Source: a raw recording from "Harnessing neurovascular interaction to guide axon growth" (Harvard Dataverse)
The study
The authors grow microvessels from human brain endothelial cells (hCMEC/D3, unlabelled) and GFP-labelled human brain vascular pericytes in a collagen/hyaluronan hydrogel inside a microfluidic device, and test their barrier function. No neurons or axons are described in this assay.

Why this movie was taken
It is one of many fields, several per device, recorded while 4-kDa FITC-dextran is perfused through the gel, outside the vessels, with or without thrombin. The file name indicates culture without flow and perfusion at 1 µL/min, and names no thrombin; day 5 is from the paper, and cells and dye are inferred from it. Grey is 488 nm fluorescence: GFP and dextran share this one channel, so they cannot be separated by colour; anything that excludes dye would look dark. It is a single confocal plane, 61 frames, 60 s apart, 0 to 60 min, 0.82 µm per original pixel (1024 px shrunk to 768 and smoothed; about 1.1 µm per displayed pixel), fixed contrast, gamma 0.7. Time 0 is frame 1; perfusion onset is unrecorded. Frames are not registered, so gel or focus drift can move cells or take them out of plane. An abrupt view change at frame 57 is an imaging artefact, inferred to be a sample or focus shift. A field need not contain a lumen.

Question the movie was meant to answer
How is dextran fluorescence distributed between the gel and any vessel lumens over time, and does it change?

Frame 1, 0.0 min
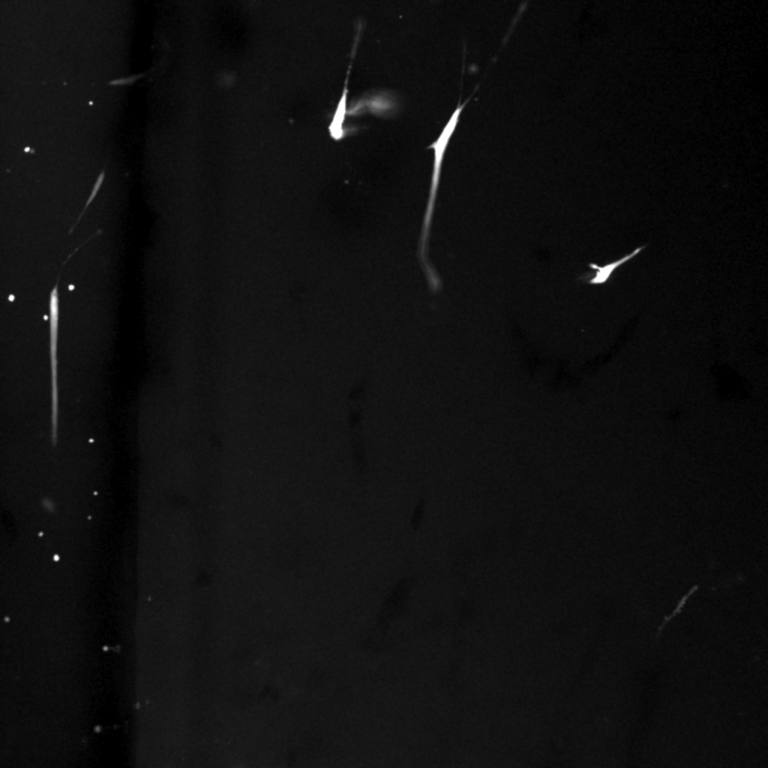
The system is a small engineered piece of brain microvasculature: unlabelled endothelial cells and GFP-expressing pericytes embedded in a collagen/hyaluronan gel. In brain capillaries, endothelial cells seal their borders with tight junctions, while pericytes lie along the outer wall and help stabilise that barrier. Here 4-kDa dextran is supplied from the gel side, so a sealed lumen should stay darker than the gel, and a leaky one should fill inward.

At the start, the brightest cells are probably pericytes, since GFP would fill the cell body and its processes. Several are spindle-shaped with long, thin extensions, one spanning roughly 200 µm, which suggests they are spread and attached to matrix fibres or to structures outside this plane. None visibly wraps a tube. The gel is only faintly bright, consistent with little dextran having arrived, although background light could contribute.

Small elongated dark patches and a dark arc in the gel probably mark unlabelled endothelial cells or cords that exclude dye; none shows a clear lumen. The long, straight dark band is much larger and could be a gel edge, device structure or dye-free gap, so darkness alone does not make it a vessel. Barrier function cannot be judged yet.

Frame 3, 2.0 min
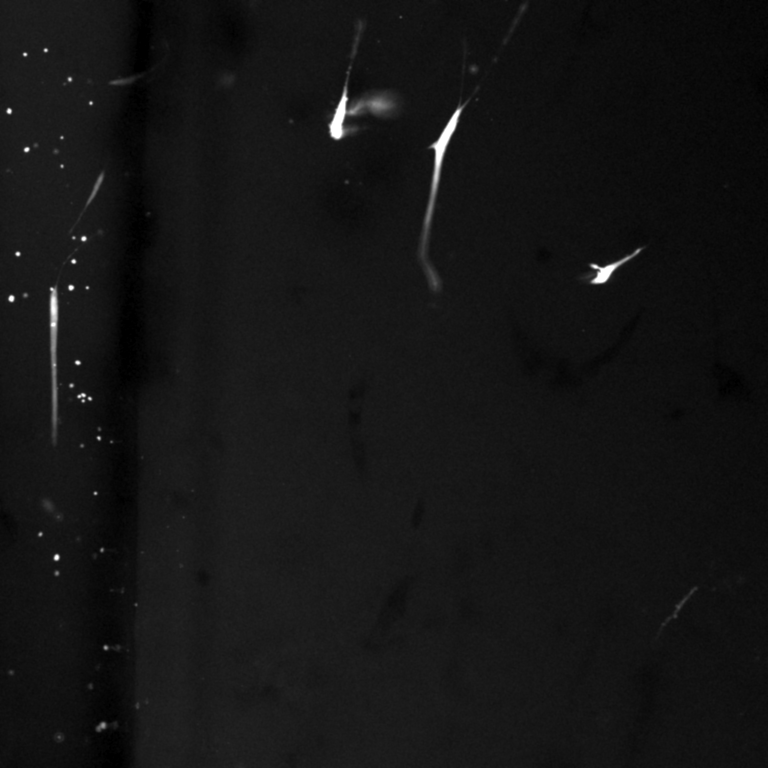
The perfusion is probably delivering fluorescent particles to the strip beyond the long dark band. Round puncta a few micrometres across nearly double in number there within two minutes, far too fast for cells to divide or crawl in. Many stay put once they appear, while at least one beside the long spindle cell shifts slightly, which fits particles carried by fluid and settling or catching on a surface. They could be dextran aggregates or cell debris; one channel cannot tell. Few appear past the band, so something keeps them back. The strip could be a fluid channel bordered by the gel, or a pocket behind a device wall where particles settle; either fits the band better than a vessel does.

Dextran is probably just starting to arrive: the gel is still dim but brightens measurably on both sides of the arc, and the strip does not brighten ahead of it. The presumed pericytes, including those in the strip, hold their shape and position, so they are probably anchored. The dark patches persist without a resolvable lumen, so there is still no evidence on barrier function.

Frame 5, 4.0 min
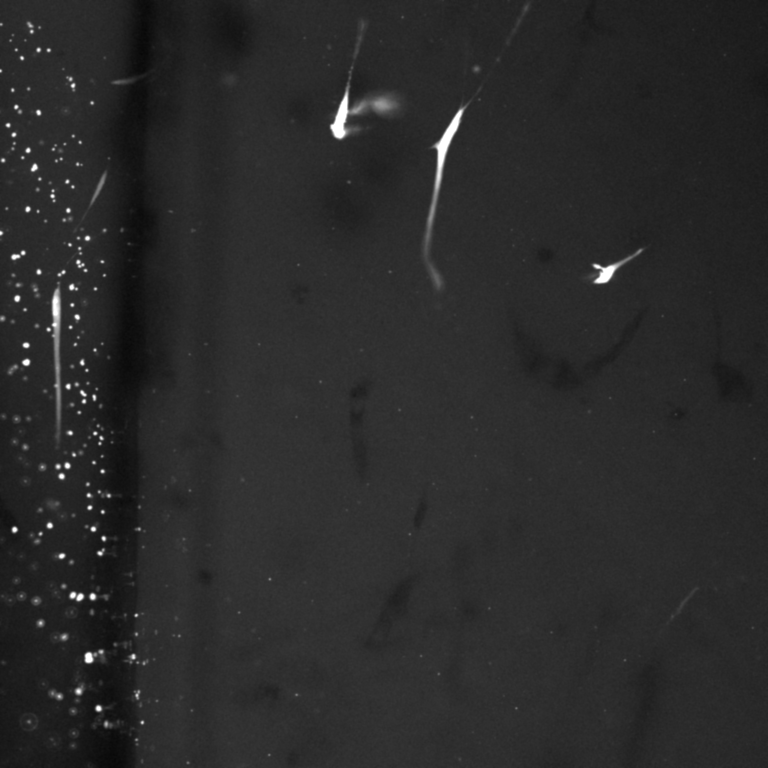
Dextran is now probably spreading through the gel. The matrix more than doubles in brightness over these two minutes. At 3 min the gel beside the band has gained about twice as much light as the gel on the far side, but by 4 min that difference has almost closed, so the dye sweeps across in roughly a minute. The dark structures become easier to see against it, which supports reading the arc, the elongated patches and the triangular patch as cells or cords that exclude dye. None encloses a separate dark lumen and the space inside the arc brightens with the gel, so dye entry into a vessel still cannot be judged.

Diffusion alone would carry 4-kDa dextran only about 150–200 µm in two minutes, from its measured mobility in water [PMC3821608], whereas the gel in view is more than 600 µm wide. Flow through the gel, or dye supplied from above or below this plane, probably contributes.

Puncta increase sharply in the strip, and small ones now dot the gel, so particles are only partly held back. The strip is an unlikely source for the dye: its upper part brightens no faster than the gel, and its lower part lags clearly behind. The presumed pericytes keep their shape, shifting together by about 1 µm as the sample drifts.

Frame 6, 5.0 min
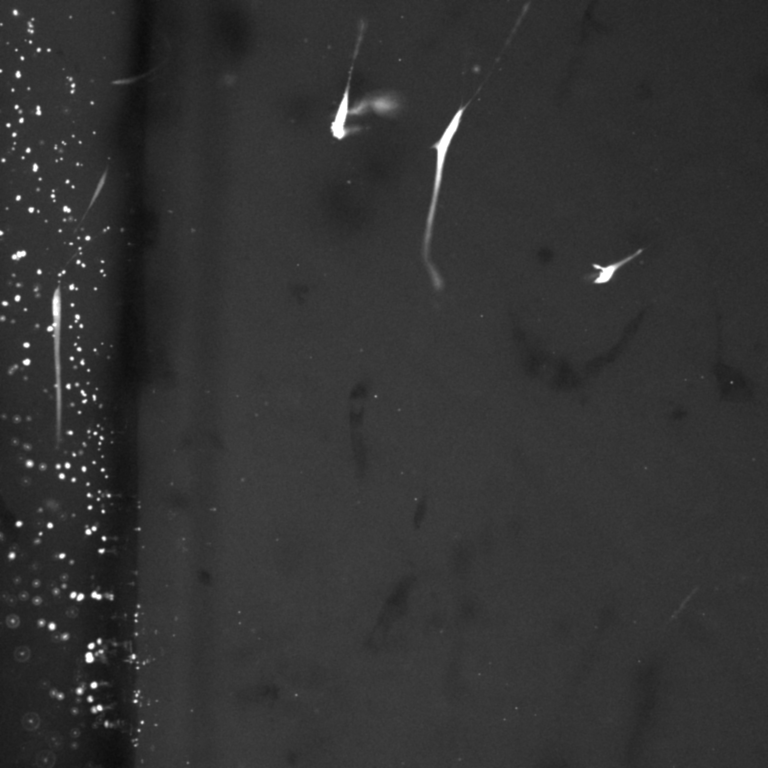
Dextran is still entering the gel quickly: in this one minute the matrix brightens by roughly a quarter to a third on both sides of the arc. The dark patches stand out at least as clearly, so the dye still seems to be kept out of these presumed cells or cords. None contains a resolvable lumen, so this shows exclusion by cell bodies, not a working endothelial barrier.

Particles continue to collect in the strip, most keeping their places while new ones join them, as expected if fluid delivers them and they lodge there. The rows of small puncta crossing the band and dotting the gel face may not be trapped particles, since many align with bright ones in the strip and could be their reflections. Within the gel, some specks persist while others appear or vanish. The speck over a small dark patch near the triangular one is gone, arguing against stable uptake there.

The presumed pericytes do not visibly remodel.

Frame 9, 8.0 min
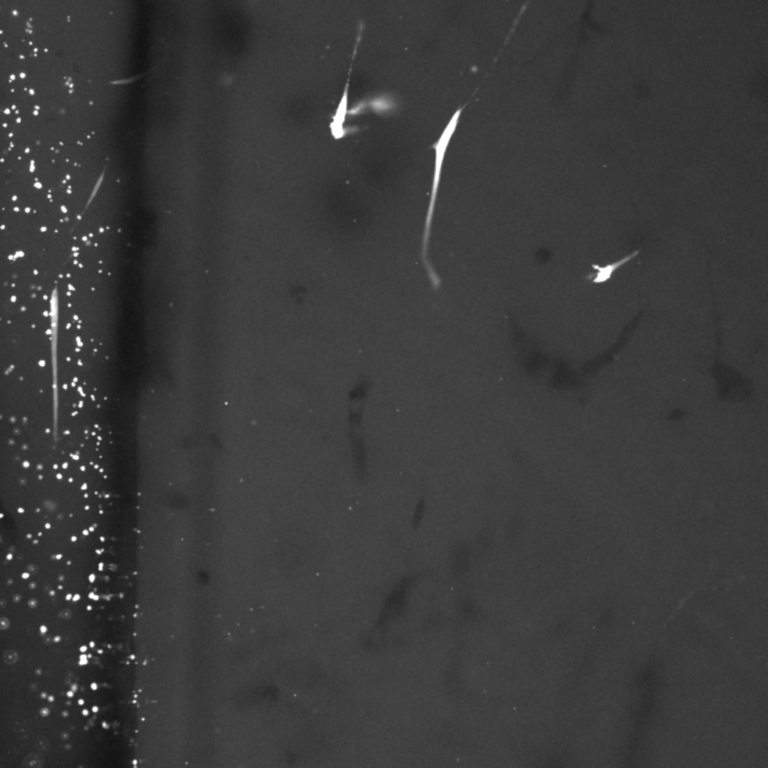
Dextran is still accumulating in the gel, but the fast phase is ending: the matrix brightens by about a fifth over these three minutes, and most of that comes in the first one. The initial sweep of dye has probably passed, leaving slower replacement of dye-free fluid. The arc, the triangular patch and the elongated patches stay dark, so the presumed unlabelled cells still seem to exclude dye. The triangular one has a thin dark extension, as a spread cell with a process would. In one elongated patch, a nearly gel-bright spot lies between dark segments. It could be a gap between neighbouring cells or a small dye-filled space, but it is too small to call a lumen, so leakage still cannot be judged.

Particles keep lodging in the strip. One arriving beside the band by 6 min stays, with fainter spots in line with it, as reflections would be. A speck over a small round dark patch at 6 min is gone at 7, more like a passing particle than uptake.

The presumed pericytes keep their shapes. The thin process farthest from the strip is losing contrast, which slight focus drift could cause without retraction.

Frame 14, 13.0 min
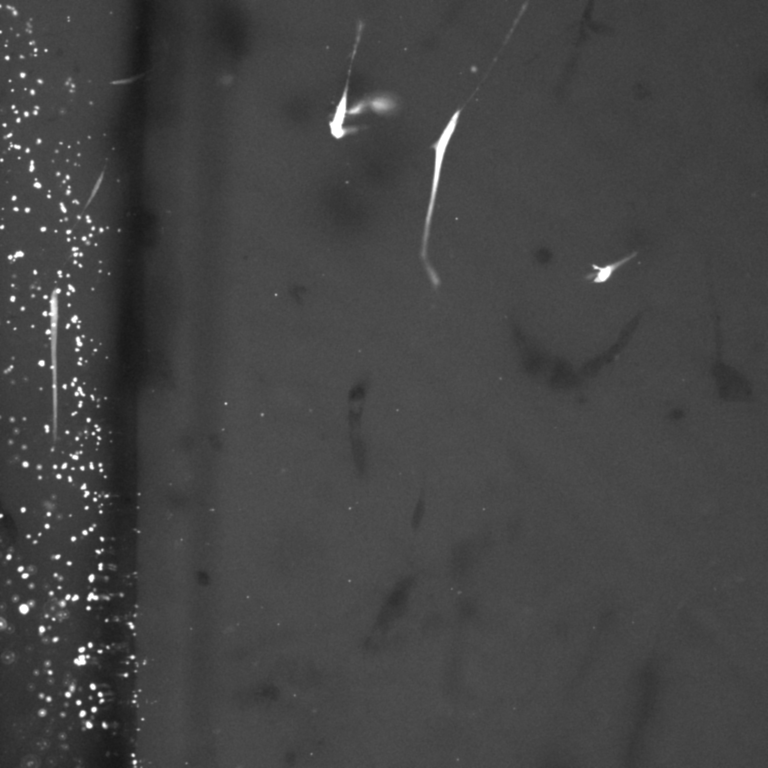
The gel is probably still filling with dextran at a slow pace. The matrix brightens by nearly a fifth across the whole field over these five minutes, with no front advancing from the strip. The upper strip brightens too, while its lower part stays darker. Such an even rise suggests that dye already surrounds this plane and its concentration is climbing, perhaps because the slow perfusion takes time to replace dye-free fluid.

The arc and the triangular patch stay at roughly two-thirds to three-quarters of the gel's brightness as it climbs. A constant proportion fits cells that exclude dye, seen through light from dyed gel above and below, better than cells that are filling. None opens into a resolvable lumen, so barrier function remains untested.

One speck in the gel stays put throughout, as a trapped particle would, while others last only a frame. A large particle newly appears in the lower strip by 13 min, so delivery continues, though more slowly than at first.

The presumed pericytes keep their shapes. The thin process farthest from the strip fades further, which fits focus drift.

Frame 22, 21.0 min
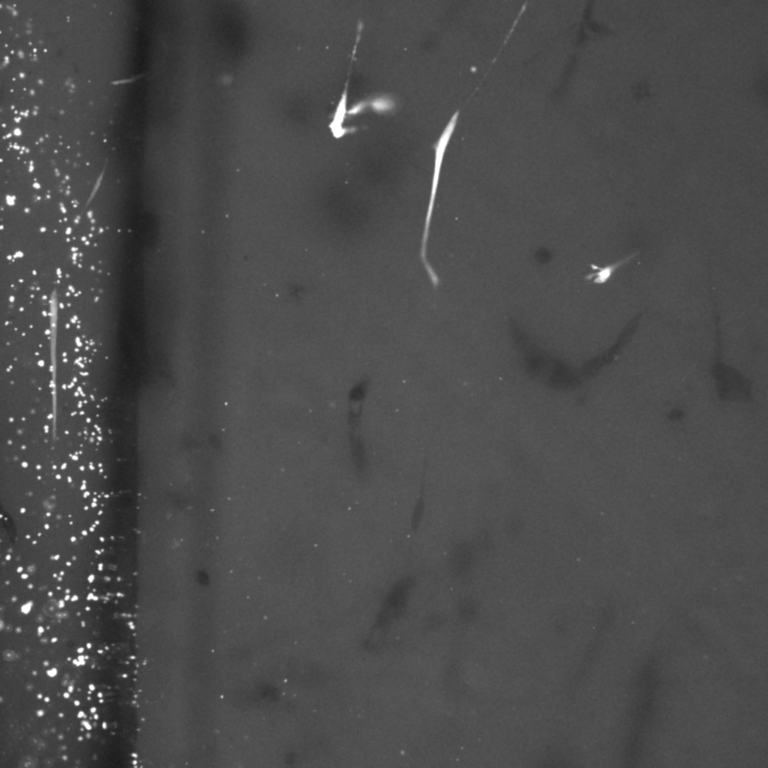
Dextran is probably still building up slowly in the gel: the matrix brightens by about a sixth over these eight minutes, again without an advancing front. The lower strip gains more than twice as much in proportion, so this pocket beyond the band is filling late. A fixed shadow would not lift like this, which suggests a poorly connected space that dye reaches after the gel.

The arc and the triangular and elongated patches stay dark, so the presumed unlabelled cells still largely exclude dye. Their outlines are easier to read. The small spindle-shaped cell shows a hair-thin dark process, and the branched dark structure near the upper edge reveals more of its length, as spread cells with long extensions would. Slight focus drift and brighter surrounding dye probably expose these more than growth does. In the elongated patch, the bright spot is now a clearer pocket with dark edges, about a tenth darker than the gel and holding that ratio. It could be a gap between cells, a vacuole or an early lumen; it rises with the gel rather than after it, so it cannot test the barrier.

The short presumed pericyte shows more distinct finger-like projections while its longer process dims. The long strip cell dims too, favouring a focus change over remodelling. Particles keep lodging in the strip, including a cluster that stays from 16 min.

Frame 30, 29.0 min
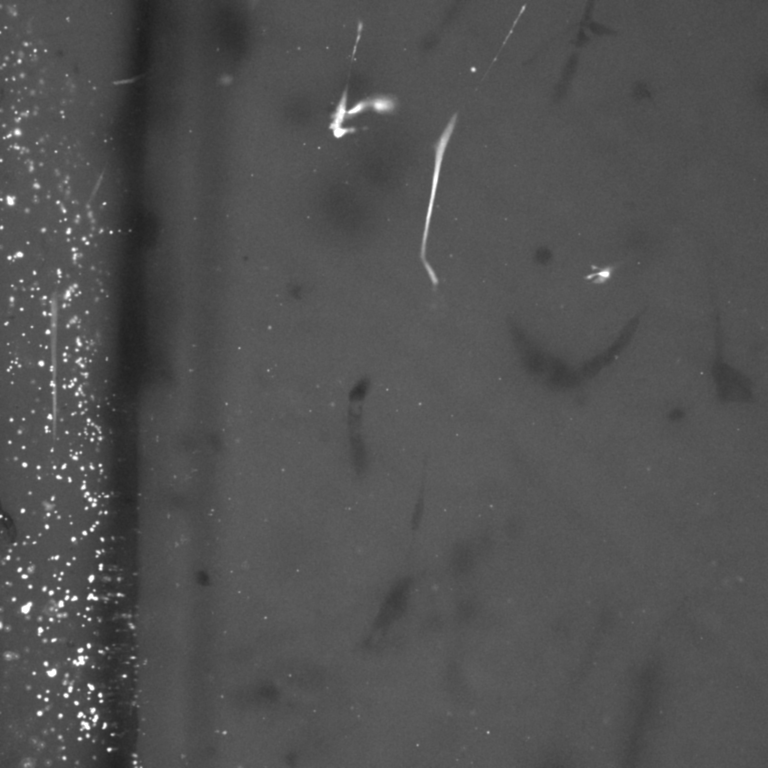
The sample is probably drifting slowly through the focal plane while the presumed pericytes stay largely unchanged. The long spindle cell's upper body, the short cell's longer process and the strip cells all dim, yet the long cell's lower part and the far end of its thin process brighten and sharpen. Bleaching or loss of GFP should dim whole cells, so a focus change fits better. That thin process is beaded, and its swellings sit where they already showed at 13 and 21 min, so they are probably a standing unevenness in its thickness that sharper focus reveals, rather than new damage.

Many upper-strip particles blur and fade in place while the lower ones stay sharp, so this is not good evidence of clearance.

Dextran rises by about a tenth in the gel, so accumulation is slowing. The lower strip continues to catch up, rising by about a quarter. The arc, triangular patch and branched structure remain dark, so the presumed unlabelled cells still exclude dye. The pocket in the elongated patch becomes less distinct; its clearer outline at 21 min was therefore probably plane-dependent, weakening my early-lumen suggestion. Barrier function remains untested.

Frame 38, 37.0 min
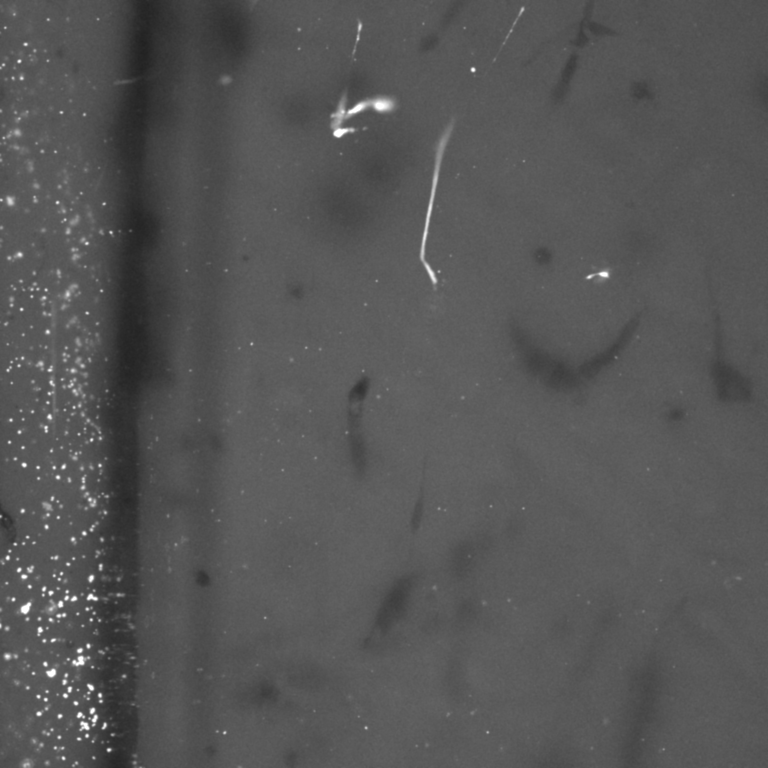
The gel is probably nearing a steady dextran level, since the matrix brightens by less than a tenth over these eight minutes. The lower strip now reaches about the brightness of the gel, so the pocket beyond the band has finished its late filling. The arc, triangular patch and branched structure stay dark, so the presumed unlabelled cells still exclude dye. None shows a separate lumen, leaving barrier function untested.

The presumed pericytes probably keep passing out of focus rather than remodelling. The long cell's upper body blurs while its bent lower end sharpens and brightens, and the short cell's longer process now appears broken. The small cell above the arc gradually shows fewer projections; retraction is possible, but drift is simpler. Meanwhile, dark processes on the triangular cell and branched structure become easier to follow, as expected if the plane is moving into them.

Upper-strip particles blur in place while many lower ones stay sharp, so the surface holding them is probably tilted. The pocket in the elongated patch is still discernible and at most slightly darker relative to the gel.

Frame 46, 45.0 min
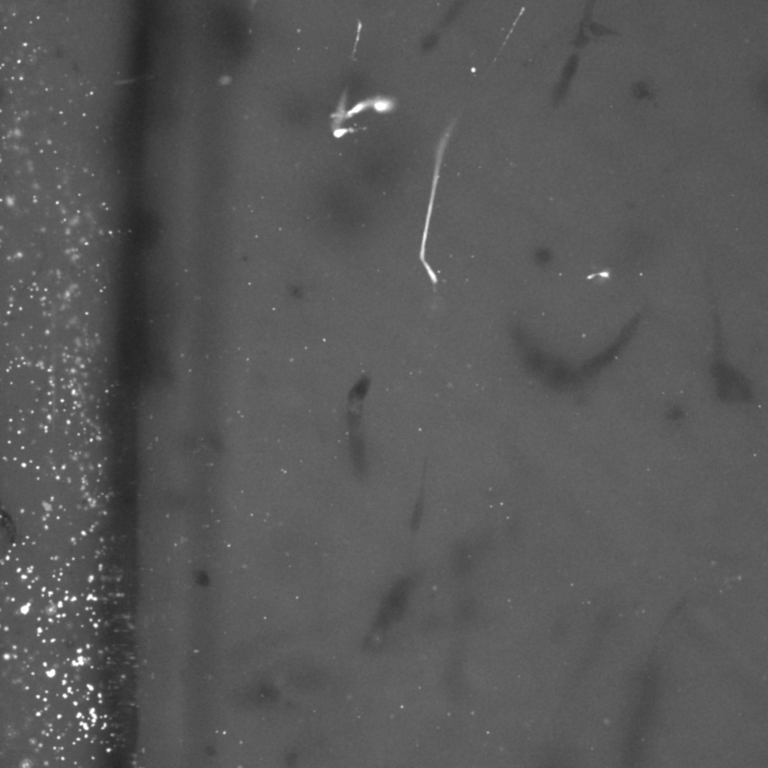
Dextran in the gel has probably reached a near-steady level, because the matrix brightens by only about 5% over these eight minutes. The arc and the triangular patch stay at about two-thirds of the gel's brightness. If they are cells, their membranes are probably still intact, since dextrans even larger than 4 kDa enter cells whose membranes have been perforated [PMC8720079]. They also keep their outlines, with no visible contraction. Slow endocytosis could go undetected here, and with no separate lumen, the junctions between endothelial cells remain untested.

Fluid is probably still moving through the matrix. Fine specks in the gel have become more numerous; more than half hold their places from minute to minute, while those that move mostly shift away from the band. Random motion would have no preferred direction, so interstitial flow is the likelier cause, with some particles catching in the matrix.

The presumed pericytes still seem anchored: the long cell's upper body dims and blurs a little further while its bent end stays sharp and in place. Most strip particles remain lodged in their established pattern.

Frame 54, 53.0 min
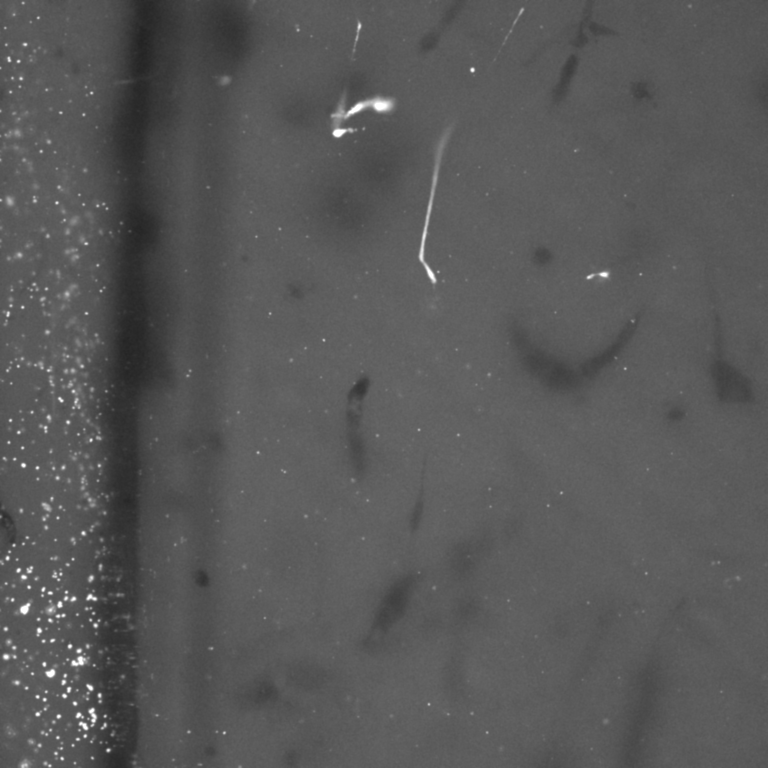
The gel and the presumed cells in it have probably settled into a steady state: dextran in the matrix shows no clear rise over these eight minutes, as expected once the gel nears the concentration of the perfused fluid. Fluid still seems to flow through it. The fine specks that can be followed from minute to minute overwhelmingly travel away from the band, at roughly 14 µm per minute, while others stay caught in the matrix.

The arc and the triangular patch stay dark with unchanged outlines. Free 4-kDa dextran should cross a cell-sized, permeable space within seconds to a few minutes, so darkness lasting this long points to a real barrier or a solid obstacle rather than slow filling. An intact cell membrane is the simplest explanation; a sealed lumen inside the arc cannot be excluded, but no separate wall is resolved.

The branched structure darkens slightly and a faint dark process beside it becomes easier to see, while the long presumed pericyte's upper body dims, which fits focus drift better than growth or retraction. The strip particles stay lodged. A speck sliding along the arc's edge toward its tip between 52 and 53 min is a particle carried past, not evidence of uptake.

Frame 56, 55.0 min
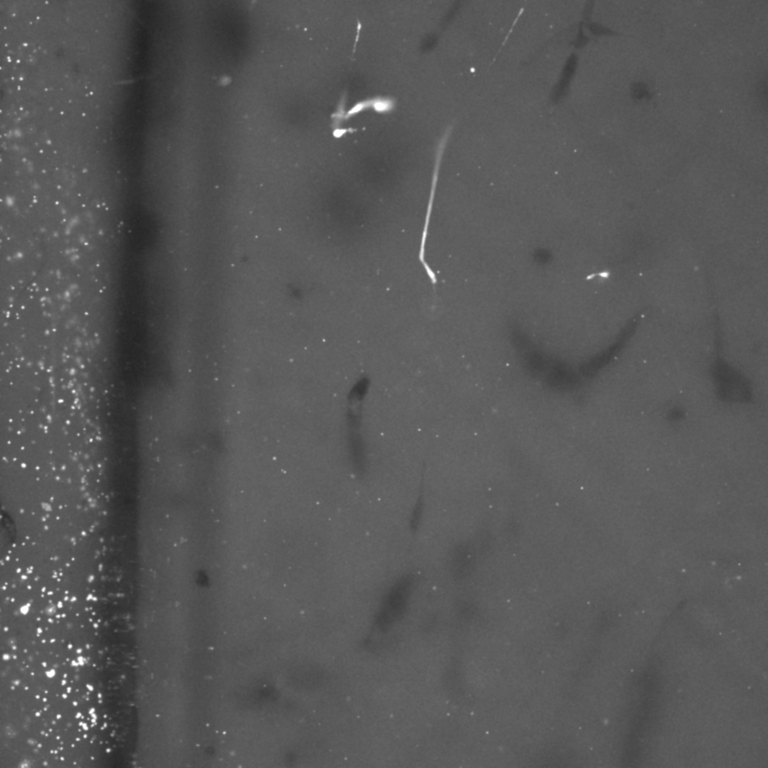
The gel and its cells probably remain at the near-steady state described at 53 min. Dextran in the matrix shows no clear rise over these two minutes, and the arc, the triangular patch and the branched structure stay dark with the same outlines. The presumed unlabelled cells therefore show no sign of sudden dye entry, as membrane rupture would cause, but with no lumen resolved, the junctions between endothelial cells are still untested.

The speck at the arc's edge moves on past its tip and by 55 min lies just outside it in the gel, and a second speck below the arc shifts the same way, away from the band. Both behave as particles carried by fluid through the matrix, not as dye taken up by a cell. Elsewhere in the gel, more than half of the specks, including a close pair, hold their places while the rest move, as expected if many particles are trapped and others drift through.

The presumed pericytes keep their shapes, and the strip particles stay lodged.

